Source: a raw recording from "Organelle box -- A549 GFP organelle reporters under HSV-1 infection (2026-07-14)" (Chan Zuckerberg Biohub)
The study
Live A549 human lung adenocarcinoma cells, each well carrying one GFP-tagged organelle marker, were left uninfected or given mCherry-tagged herpes simplex virus 1 (HSV-1) at MOI 3 and imaged on a spinning-disk confocal.

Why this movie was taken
It is one of many fields collected to follow organelle reporters with and without infection (for this marker, 32 infected and 17 uninfected fields); it was not chosen for what it shows. This field received virus. Four panels show the same field. Top left: GFP-tagged ATP1B3, a plasma membrane marker, as a maximum projection that may not span the cells' whole depth. Top right: label-free phase, one plane. Bottom left: the virus's mCherry, a reporter of infected cells, one plane. Bottom right: Hoechst (DNA), one plane. There are only 6 frames, at 0, 3, 6, 9, 12 and 15 h after virus was added, so cells can move, divide or detach unseen between frames. Scale 0.351 µm per pixel. Fluorescence is shown at fixed contrast with gamma 0.7; the brightest parts can saturate. Bleaching, drift and focus were not corrected.

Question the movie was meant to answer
Do the ATP1B3 signal, cell shape, nuclei and viral mCherry change over 15 h after virus is added, and if so, when and in which cells?

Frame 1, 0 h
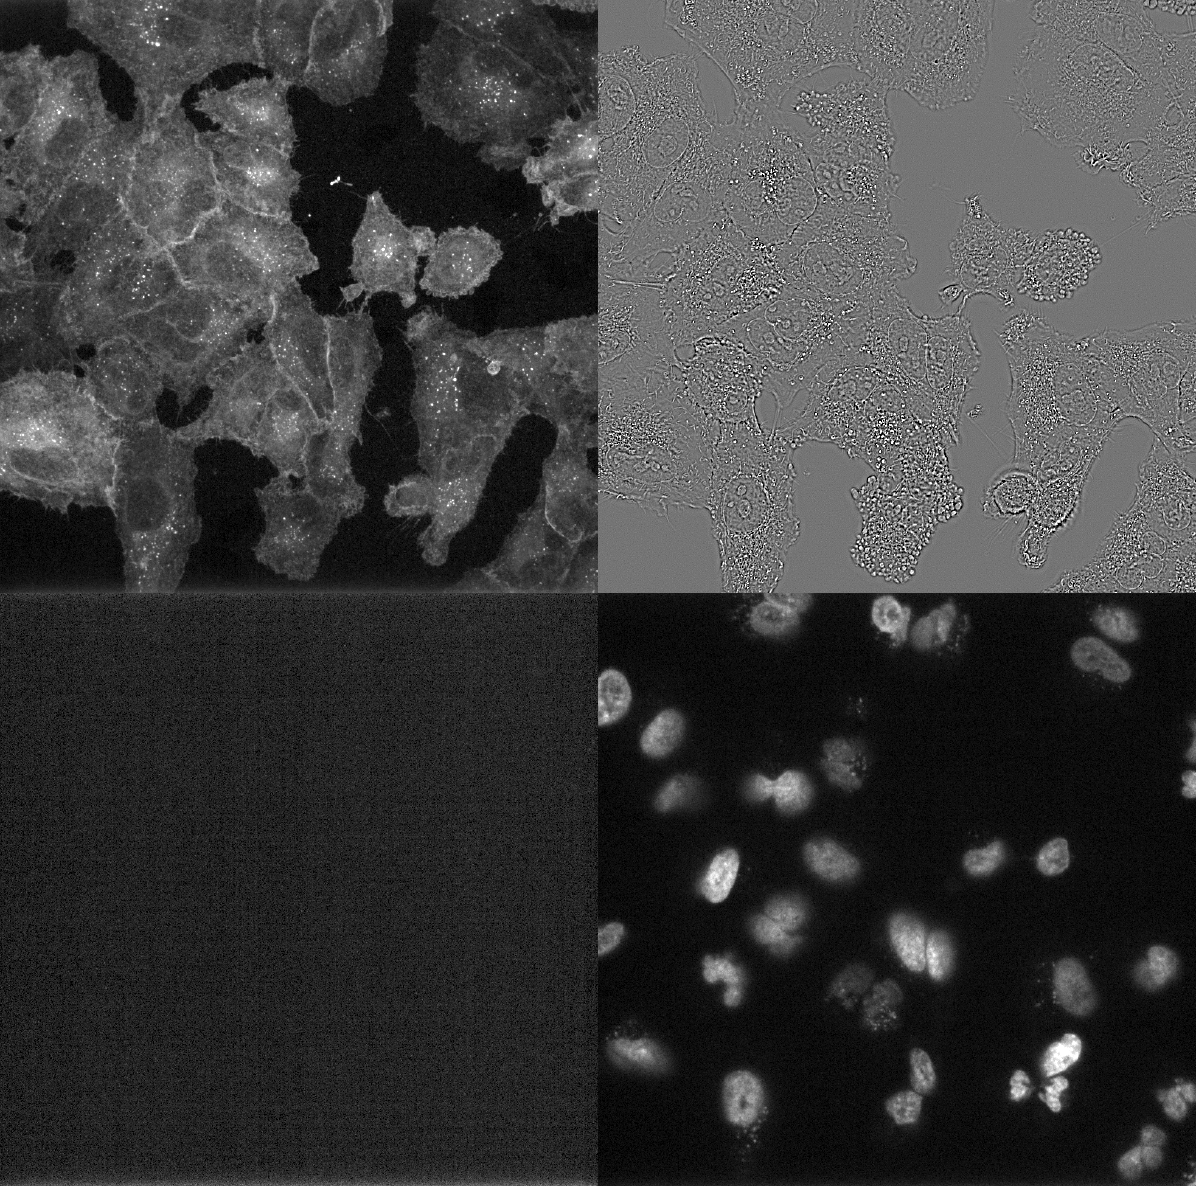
A549 cells, a line from lung adenocarcinoma, here form flat epithelial islands with gaps between them. ATP1B3 is the β3 subunit of the sodium pump; β subunits help the catalytic α subunit fold, leave the ER and reach the surface, where the pump exchanges three Na⁺ for two K⁺. The tagged protein lies over the cell surfaces and fine edge protrusions. It looks strongest along cell contacts, where two membranes meet and are seen edge-on. Bright intracellular dots, often clustered beside the nucleus, are probably endosomes or lysosomes carrying internalised pump.

HSV-1 delivers its genome to the nucleus, expresses genes in sequence and buds progeny through host membranes. The experiment asks whether this disturbs the surface marker, adhesion and nuclei. At MOI 3, about 95% of cells would receive virus if infection were random and efficient.

For now, mCherry is at background, so no cell shows detectable viral reporter, though lone particles could be missed. Most cells are spread, with oval nuclei. The culture is not uniformly healthy, however: several nuclei are lobed or fragmented, and a few cells are rounded or covered in bleb-like vesicles. These defects are present too early to be credited to viral replication, so later damage must be judged against them.

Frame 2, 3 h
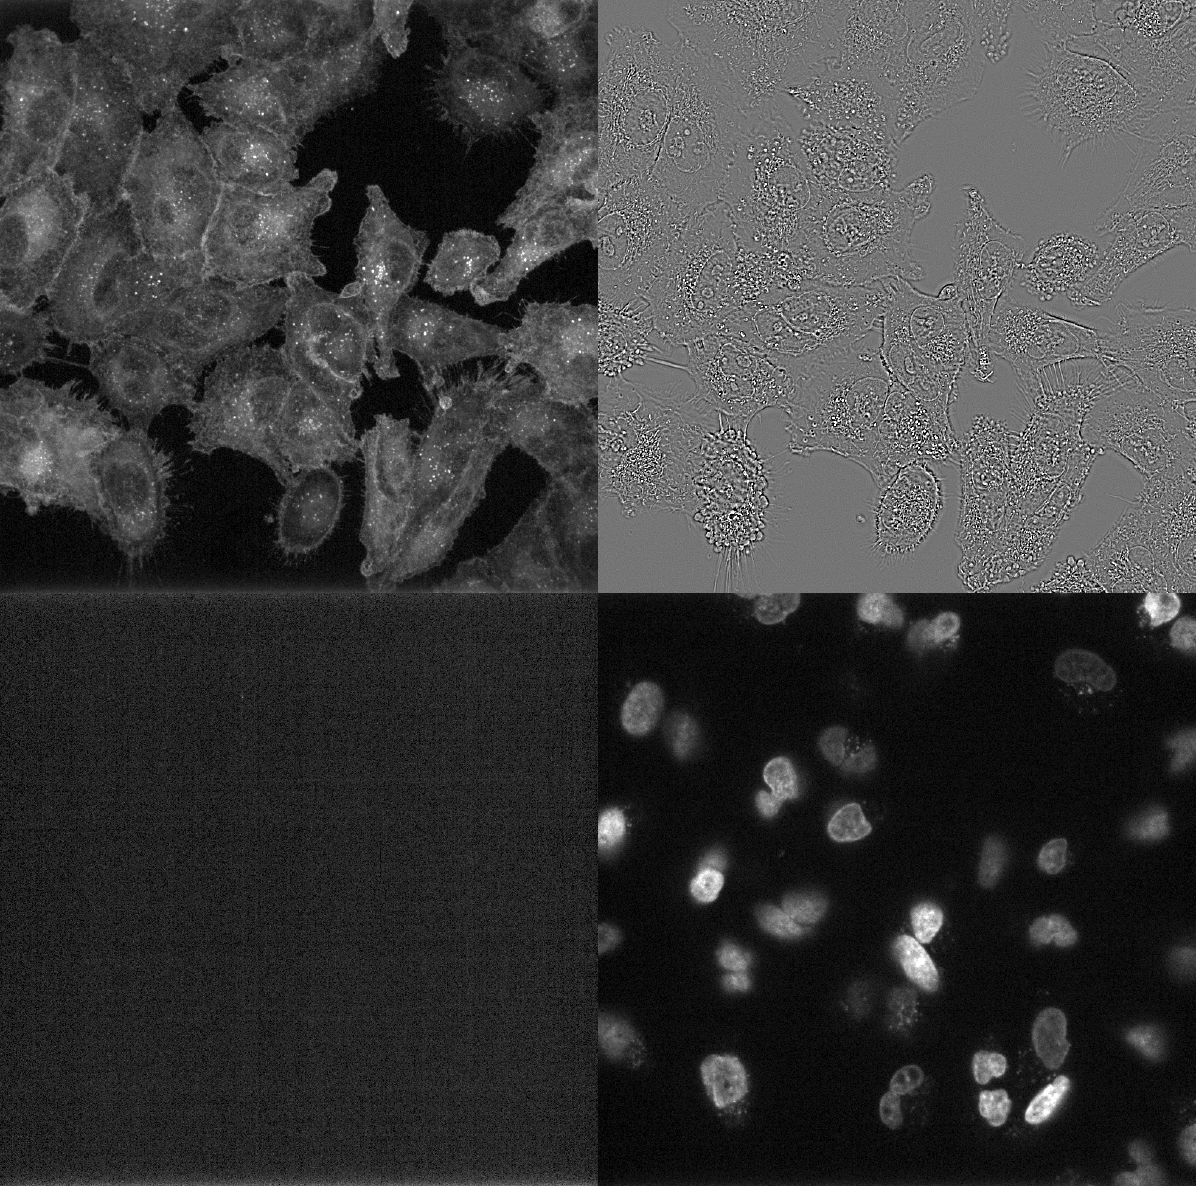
The cells are remodelling their edges and shifting within the islands, but none yet shows detectable viral reporter. Several have pulled in part of their spread area: the long cell at the lower left edge is now a compact oval covered in blebs, and ATP1B3 marks a fringe of thin membrane strands around it and some neighbours. These are probably retraction fibres, left attached to the substrate as the cell body withdraws, although some may be filopodia. Bright contacts are now fewer and patchier, while the surface and perinuclear dots persist, which suggests rearranged contacts rather than wholesale loss of the pump.

Ordinary migration could do this, but in uninfected fields of the same experiment contacts stay bright and cells begin filling their gaps over these 3 h, so exposure to virus may contribute before mCherry is detectable. Two cells fit this: the one near the top right and a smooth oval cell below the central island have the most DNA-rich nuclear rims and the weakest ATP1B3 around the nucleus.

The earlier reading of damage was too broad: two rounded cells with small, compact nuclei appear to have spread, with larger nuclei, so they were probably recent daughters. The isolated blebbed cell is also still attached, with smaller surface bumps.

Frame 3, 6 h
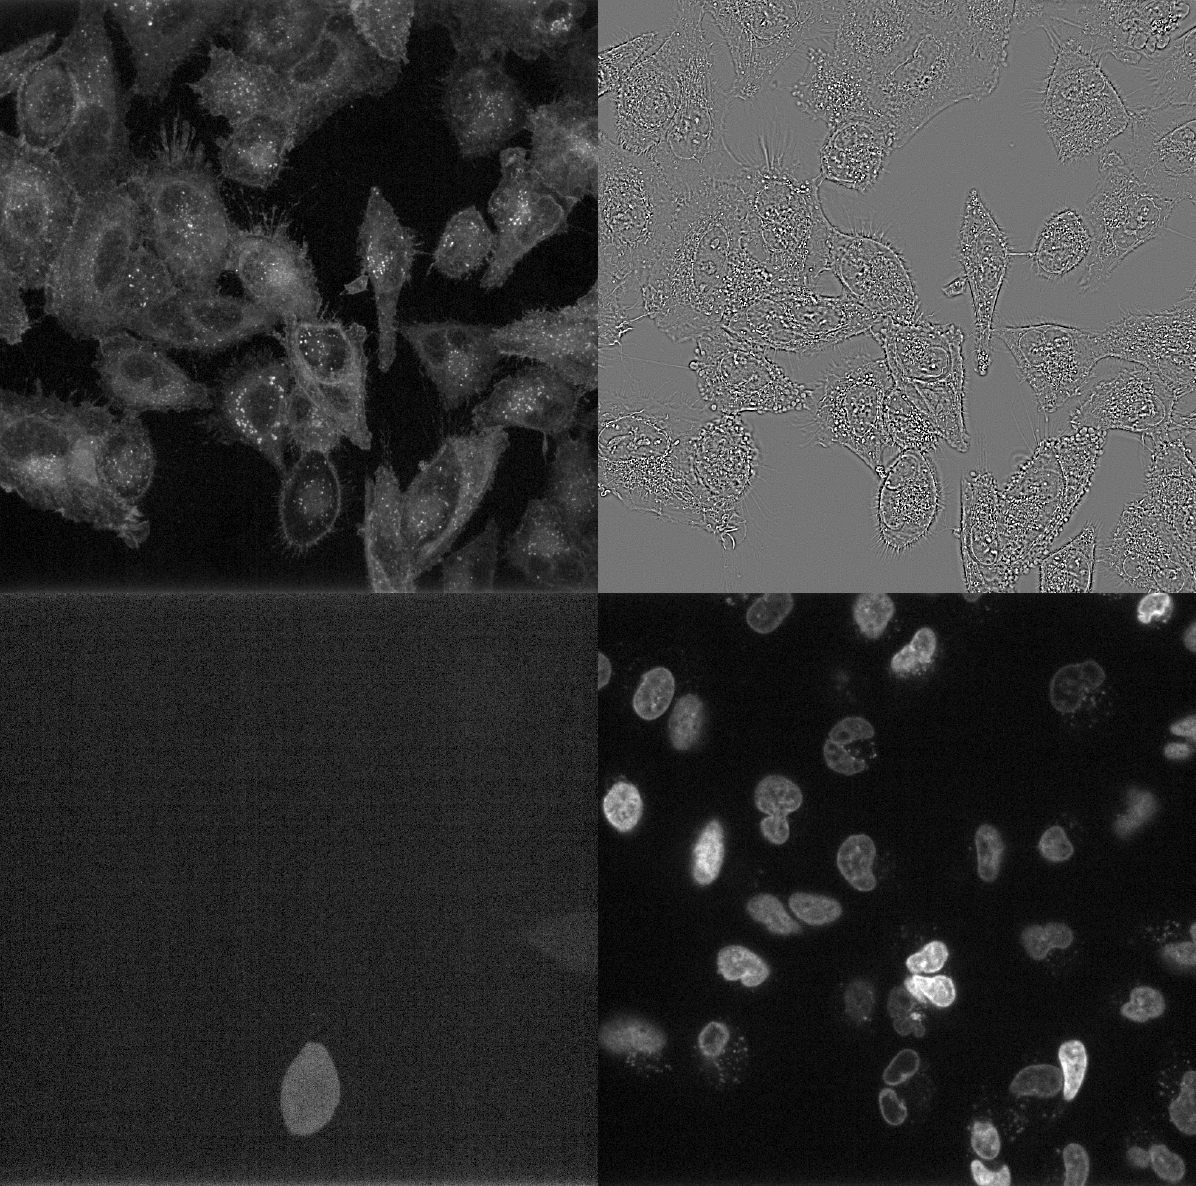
Viral gene expression has become detectable, but only in a minority of cells. The compact oval cell at the lower edge of the central island now carries clear mCherry throughout its body, a cell at the right edge is weaker but distinct, and the spread cell near the top right is barely above background. Others may be infected but still below detection, since entry and gene expression vary from cell to cell.

The oval cell had already contracted by 3 h, so its shape change preceded detectable reporter. It stays attached and keeps ATP1B3 at its rim and in internal dots. Its two nuclear bodies, perhaps lobes of one nucleus, now have DNA-rich rims and dim centres, as does the nucleus of the top-right cell. HSV-1 replication compartments can push chromatin outward, but hollowing was already suggested at 3 h and sharper focus may exaggerate it now.

ATP1B3 has begun to fall: the typical cell signal is about 40% below its starting level, against 15–20% in uninfected fields. In the oval and top-right cells the signal around the nucleus is less than half that of reporter-negative cells.

Reporter-negative cells are also narrowing, leaving fringes of probable retraction fibres and wider gaps between islands, whereas uninfected cells close their gaps over the same period. Exposure to virus is therefore the likelier cause, although this does not show which of these cells are infected.

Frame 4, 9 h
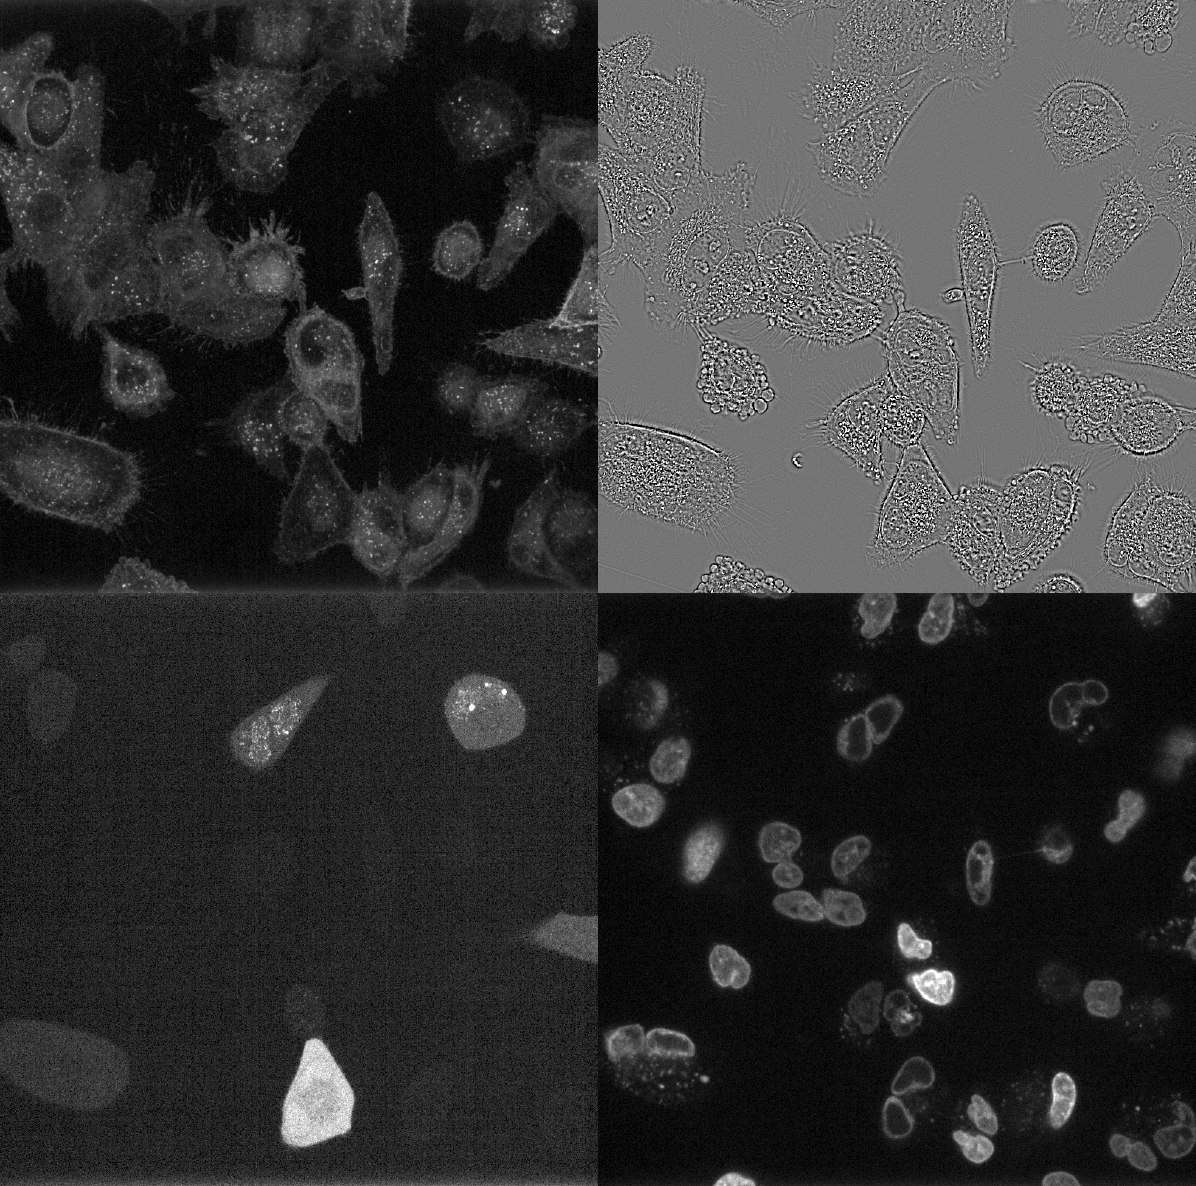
Viral gene expression is spreading through the population and rising within cells. The first positive cell is much brighter, the right-edge cell has brightened, and two cells toward the top are now clearly positive with mCherry foci. These foci may be assemblies of a tagged viral protein or endosomal accumulation. Several more cells are faint, but most remain below detection.

Nuclei in the brighter central and upper positive cells have thin DNA rims around dim interiors, consistent with replication compartments displacing chromatin. The spindle cell, with mCherry barely above background, has a similar nucleus, so hollowing does not require strong reporter.

The first cell has re-spread into a polygon, so its earlier contraction was reversible. Meanwhile, reporter-negative cells at left and right have rounded and blebbed, so blebbing does not track mCherry. At lower left, a faintly positive cell now holds two adjacent nuclei within one smooth outline; fusion is possible, but an unseen rearrangement is too.

ATP1B3 remains on surfaces and internal dots but is now less than half its starting level in the typical cell. Uninfected fields lose only a fifth to a quarter and are nearly confluent, while these islands keep breaking up. Bleaching alone therefore cannot explain the loss; reduced synthesis or removal from the surface could.

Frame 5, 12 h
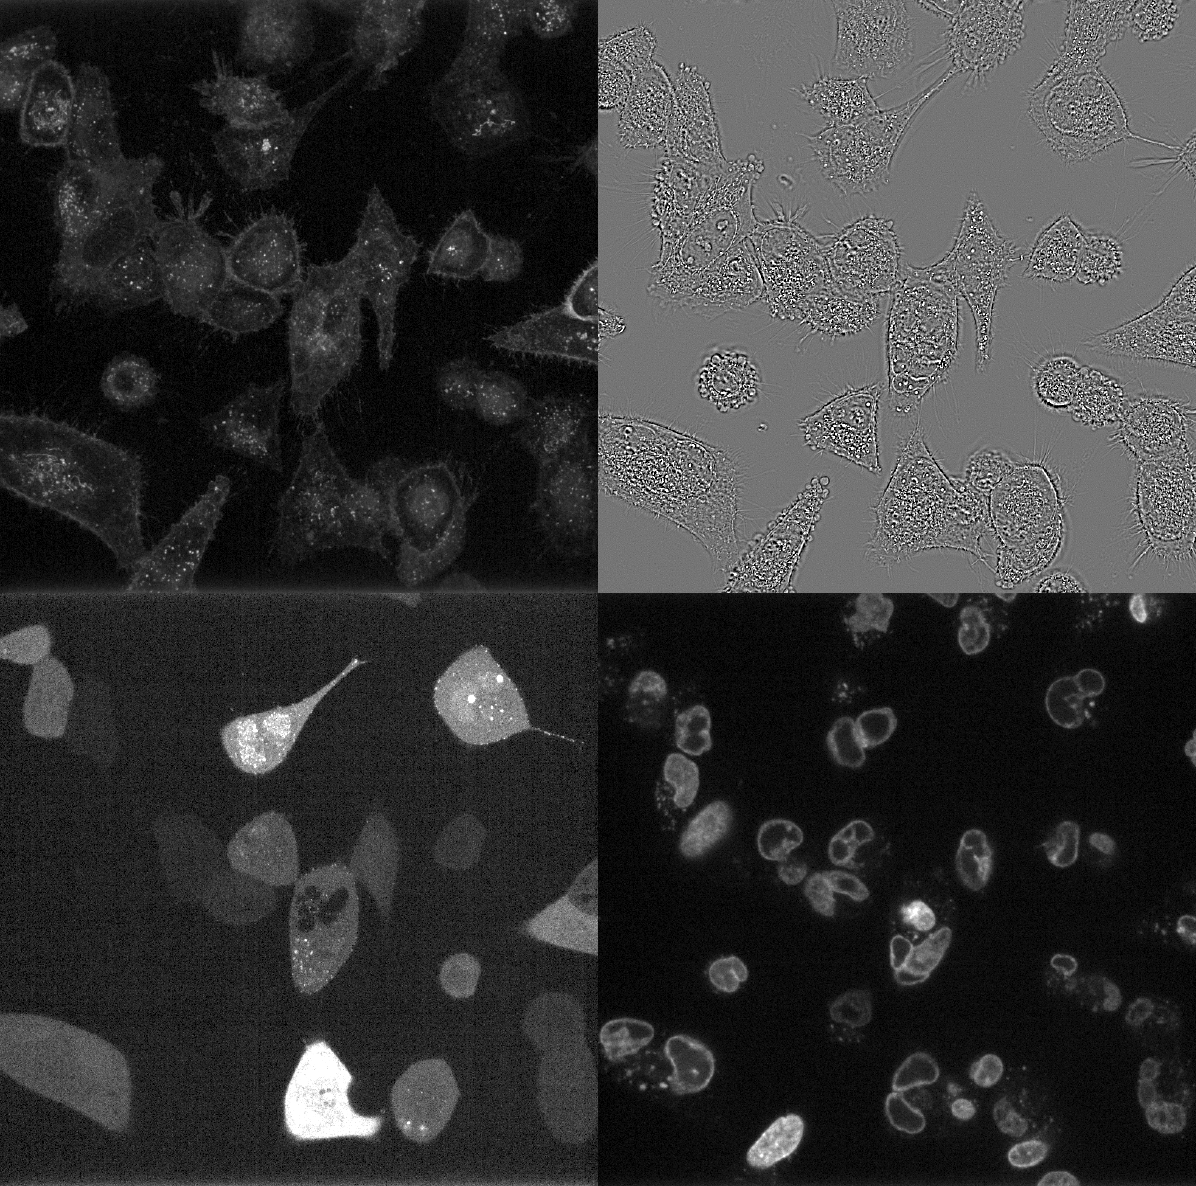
Viral gene expression has become widespread: about two-thirds of the cells now carry mCherry, while earlier positives have brightened. This staggered onset could reflect variable entry and gene expression, or some later spread.

The two upper positive cells sharpen the earlier reading of their foci. The granular signal in one and the largest foci in the other overlap the nuclear bodies, making endosomal accumulation less likely and nuclear assembly of a tagged viral protein more likely. The second cell also has dots along its edge and thin process, possibly virus particles or transport carriers.

The hollow-nucleus spindle cell has risen from barely detectable to clearly positive. The triangular cell left of centre has a DNA-rimmed nucleus but no detectable mCherry, so chromatin displacement may precede detectable reporter. Two cells at left and lower left, still reporter-negative, keep evenly filled nuclei, although the negative blebbed cell does not.

The central positive cell contains mCherry-free compartments near condensed DNA, perhaps vacuoles or an engulfed cell. Even the brightest cell remains attached and spread, so infection has not abolished its adhesion. ATP1B3 still outlines cells and marks internal dots, but its typical signal has fallen by about 70%, in reporter-positive and reporter-negative cells alike. Uninfected fields lose only about a fifth to a quarter, so the loss belongs to the virus-exposed culture.

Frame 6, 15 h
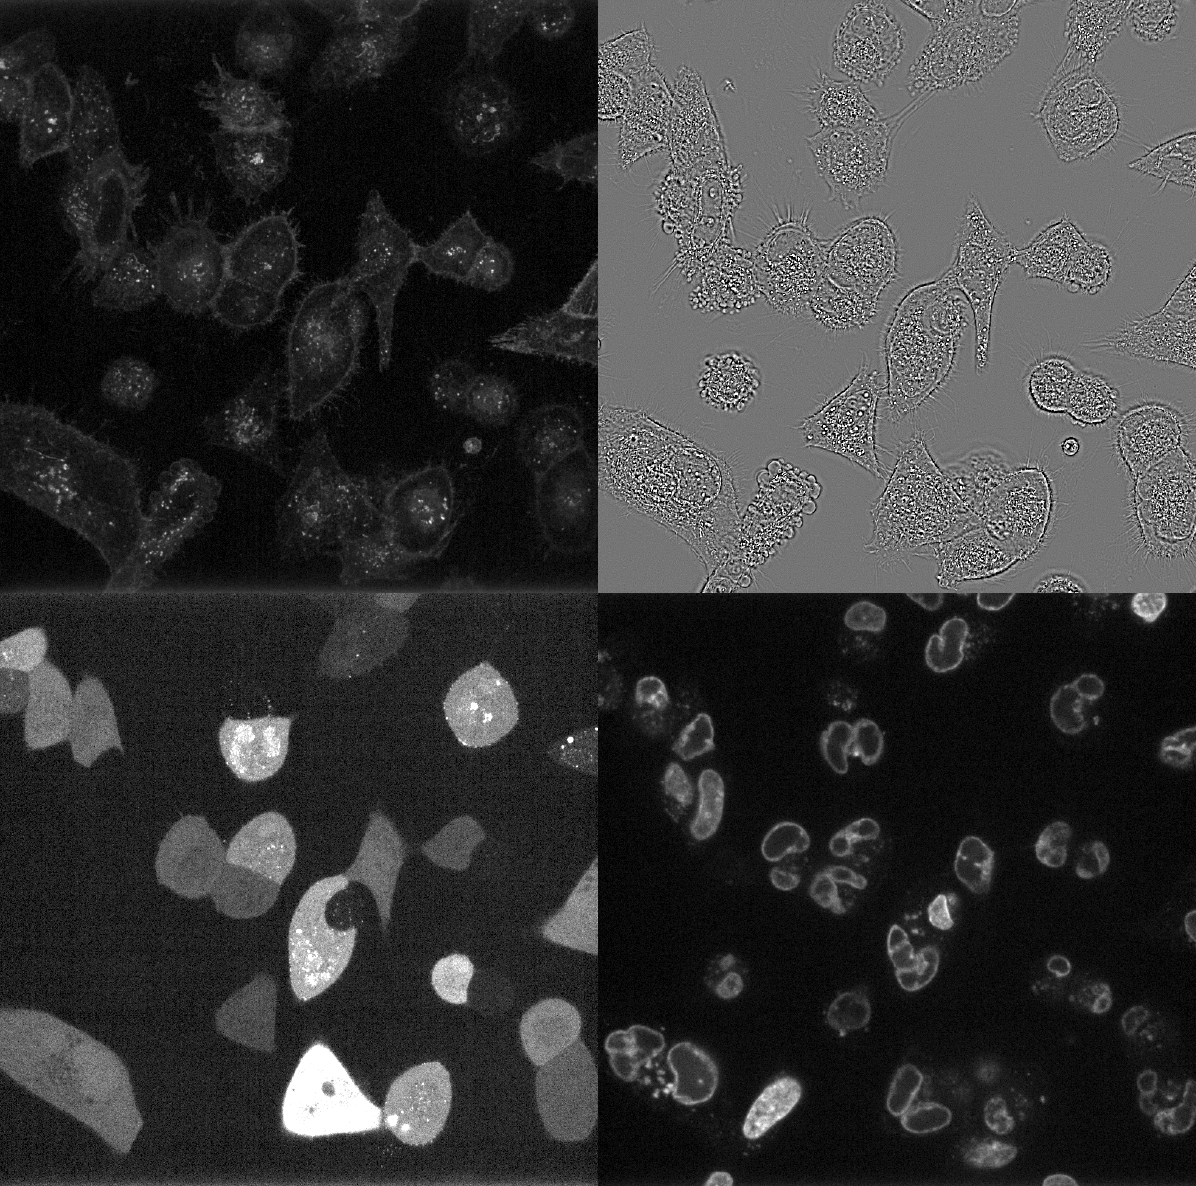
Viral gene expression now reaches most cells and is still rising in most earlier positives. Both upper positive cells have withdrawn their thin processes and become compact. The left one leaves mCherry dots over its reporter-negative neighbour, perhaps virus particles or debris on retraction fibres. The central cell's growing foci overlap its hollow nuclei, supporting nuclear assembly of a tagged viral protein. The triangular cell, previously hollow-nucleated but reporter-negative, is now positive, which strengthens the case that chromatin displacement can come first.

The central cell's mCherry-free compartments have resolved into one pocket around the condensed DNA, open at the cell's margin. A partly wrapped dying cell now looks likelier than vacuoles.

The strongest blebbing is in reporter-negative cells: the left and lower-left cells with evenly filled nuclei now bleb heavily. They may be stressed, or infected without detectable viral expression. In other work, HSV-1 proteins restrain apoptosis [PMC4859980], which might help reporter-positive cells stay smooth.

The brightest cell remains spread. ATP1B3 persists at rims and in dots, but the typical cell keeps only about a quarter of its starting signal, against about four-fifths in uninfected fields. Over 15 h, nuclear hollowing, pump-marker loss and retraction all accompany virus exposure; the marker loss is not confined to reporter-positive cells.

